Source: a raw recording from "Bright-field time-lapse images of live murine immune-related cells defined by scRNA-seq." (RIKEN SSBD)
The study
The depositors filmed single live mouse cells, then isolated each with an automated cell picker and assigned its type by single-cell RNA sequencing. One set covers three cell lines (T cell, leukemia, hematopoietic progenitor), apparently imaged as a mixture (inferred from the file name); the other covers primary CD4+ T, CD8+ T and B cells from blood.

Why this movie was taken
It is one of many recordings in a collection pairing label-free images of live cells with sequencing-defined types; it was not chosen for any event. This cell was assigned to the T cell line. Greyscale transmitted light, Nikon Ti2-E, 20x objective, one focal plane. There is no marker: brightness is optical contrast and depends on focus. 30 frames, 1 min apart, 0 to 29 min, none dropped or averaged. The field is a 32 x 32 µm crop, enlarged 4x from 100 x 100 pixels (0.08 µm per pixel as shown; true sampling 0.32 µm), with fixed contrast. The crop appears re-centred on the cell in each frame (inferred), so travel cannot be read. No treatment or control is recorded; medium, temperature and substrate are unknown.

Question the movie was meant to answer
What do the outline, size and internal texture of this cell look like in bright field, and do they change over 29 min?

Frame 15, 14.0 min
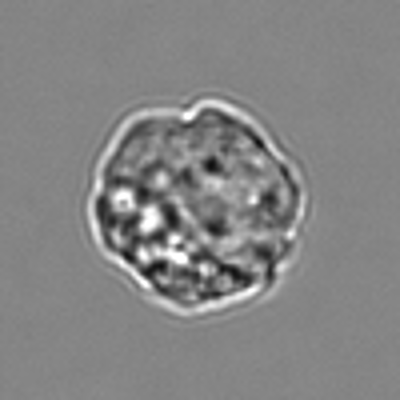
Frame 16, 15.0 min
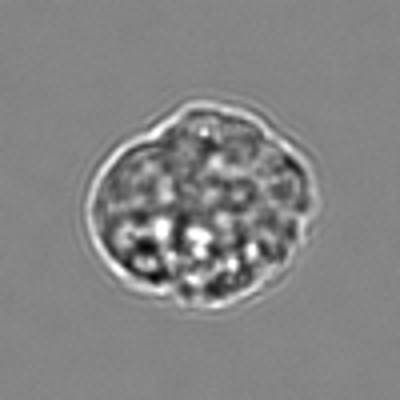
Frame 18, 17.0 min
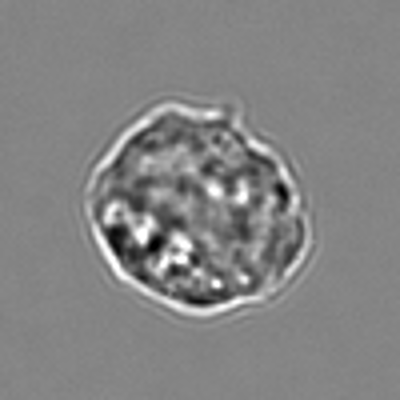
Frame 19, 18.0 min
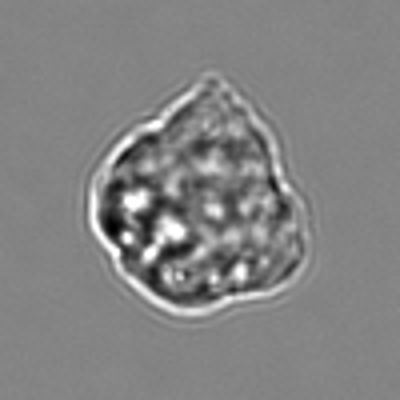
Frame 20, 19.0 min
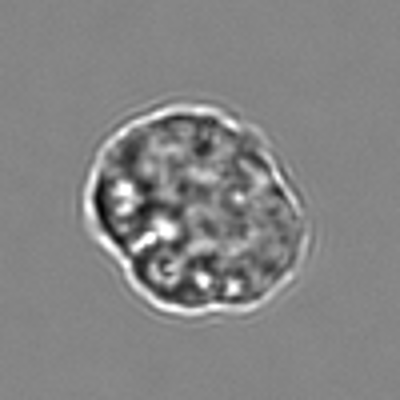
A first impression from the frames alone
Hidden polarity: the largest bulges keep returning to the pole away from the granules. No front lasts, but the site of protrusion does not look random. The notched bulge and apex at 14-16 min, knob at 17, cone at 18, corner at 20, dome at 23 and 25, cone at 26 and shoulder at 27 all lie in roughly the same broad sector. The granule pocket stays on the other side, where the rim mostly shows only dents or clefts. In polarized lymphocytes the centrosome and many organelles usually lie behind the nucleus, away from the front. The cell may therefore keep a weak axis that never matures into a stable front. Counter-evidence is a blunt point beside the granules at 28 min. My notes stressed the lack of a lasting front and missed this repeated location.

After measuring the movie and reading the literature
Cell bulges mostly form beside, not opposite, granules
In one rounded mouse T-line cell, the largest bulge of the minute lay in the third opposite the granule cluster in only 5 of 16 minutes; bulges were mostly at the sides and somewhat rarer over the granules, so a hidden front-to-back axis is not established.

In this one rounded T-line cell, the largest bulge of the minute lay in the third opposite the granules in only 5 of 16 frames from 14 to 29 min; it was on a flank in 7 and near the granules in 4. That speaks against the proposed rule that the largest bulges keep returning to the far pole. The tests a polarity axis needs, namely direction of travel, nucleus and centrosome position, and actin or myosin, cannot be run on an unlabelled, re-centred crop.

I traced the outline in all 30 frames and took the granule direction from local texture. The pocket is real, 0.38 of the radius off centre. The bulges the reader named do mostly lie 131 to 177 degrees away, including the largest, a 2.13 um cone at 18 min. The list omits a lobe 82 to 107 degrees from the granules that was the largest bulge in seven frames and is visible by eye. At 28 min a 1.29 um point rises beside the granules.

What remains is a deficit over the pocket. Of 38 late bulges, 6 were within 60 degrees, 21 on the flanks and 11 far. Of 53 bulges over the whole movie that several outlines agree on, 6 were near, 31 on the flanks and 16 far; about 18 each would be even. Thus bulges favour the flanks, not the far pole. The deficit is weaker where only bright rim is used late (3 of 16, p=0.14) and unclear early on two simpler outlines. The rim is also fainter away from the granules, so optics and outline error could make part of it. A single focal plane hides bulges toward or away from the objective, and one frame per minute may miss brief ones. Re-centring removes travel but should not by itself rotate angles (inference).

A link that turns with the cell is not shown. Late, a fixed dish axis does almost as well. Shifting the granule angle in time looked decisive with one outline but failed with three others, and a cell with no pocket scored the same. The 0 of 4 other measured cells with such a pocket leave repetition untested; one still gave p=0.04.

The best reading is spontaneous cortical bulging at sites that last minutes, perhaps with a quieter cortex over the granules; the mechanism is untested. The nearest paper I opened shows the MTOC behind the nucleus in migrating T cells and blebbing after microtubule loss; shape-dependent bleb siting is known in Dictyostelium. Only the bulge deficit over a granule pocket, in one cell, is left as new.

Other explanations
1. Weak front-rear axis with the organelles behind (first reader), about 12 percent. For: named bulges at 131-177 degrees; fewer bulges over the pocket. Against: largest bulge far in only 5 of 16 frames; far third not enriched; antipode flattened on average; 28 and 29 min bulges beside the granules. Untested: travel (crop re-centred), nucleus, centrosome, actin.
2. Dish- or optics-fixed sites (contact, flow, illumination, focus), about 13 percent. For: at 14-29 min a fixed lab axis does almost as well as the granule axis (-0.127 and -0.149), and the largest bulge clusters at R=0.43 in the lab frame, 0.37 in the granule frame. Time-shifting the granule angle was lower than all 29 shifts with the ridge outline, but 5, 10 and 18 of 29 shifts did as well with the threshold outlines and 5 of 29 with the consensus; the leukemia cell, with no pocket, also scored 0 of 29. That test therefore does not tie the bulges to the granules. Against: lab directions differ between movies.
3. Chance, selection of striking frames and outline error, about 10 percent. For: post hoc window; rim brightness falls from 57 near the pocket to 40 far from it at 14-29 min, so the outline is less certain away from the granules; inward cut on the faint right rim at 21 min. Against: deficit also in bulges confirmed by several outlines; cone and flank lobe plainly visible.

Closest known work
Nearest: PMC2808253 (opened at passages). Migrating CCRF-CEM T cells have the MTOC behind the nucleus in the uropod; unstimulated ones lack polarized F-actin; microtubule loss gives blebbing, frequent turning and less persistence. Same: T-line cell, unstable protrusions, organelle-rear scheme. Differs: chemokine-driven human cells with markers; no bulge angle against granules in the passages read.
PMC5532237 (opened at passages): Dictyostelium bleb sites predicted from local concavity; blebs form on either side of pseudopods from concave flanks. Same: non-random sites set by shape. Differs: organism, chemotaxis under agarose, no organelle reference.
PMC7028084 (opened at passages): Arp3 knockdown causes blebs in primary CTLs, at the leading edge; none in controls. Differs: perturbed migrating cells, no link to organelle position.
PMC10778383 (not opened; abstract opening): vimentin distribution is associated with which HT1080 cells bleb; between cells, not an angle in one cell.
PMC4328143 (not opened; abstract opening): contractility fluctuations trigger a switch to a polarized stable-bleb form; no such switch here.
Left as new: only the bulge deficit over a granule pocket in one rounded, unlabelled cell.

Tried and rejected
Single threshold outlines as the main measure: they sit outside the rim and blunt cones, so used for robustness and consensus. Time shift of the granule angle as evidence for a cell-bound link: 0 of 29 with the ridge outline, but 5, 10, 18 of 29 with the others, and 0 of 29 in a cell without a pocket; withdrawn. Bright-spot centroid as granule direction: similar late, noisier at 4-8 min. Lab bias shared by all movies: not seen. Texture axis as a granule proxy in other cells: weak, median jumps 32-76 degrees. Largest bulge at the antipode as a rule: 5 of 16. Curvature by angle: noisy at 0.32 um sampling.

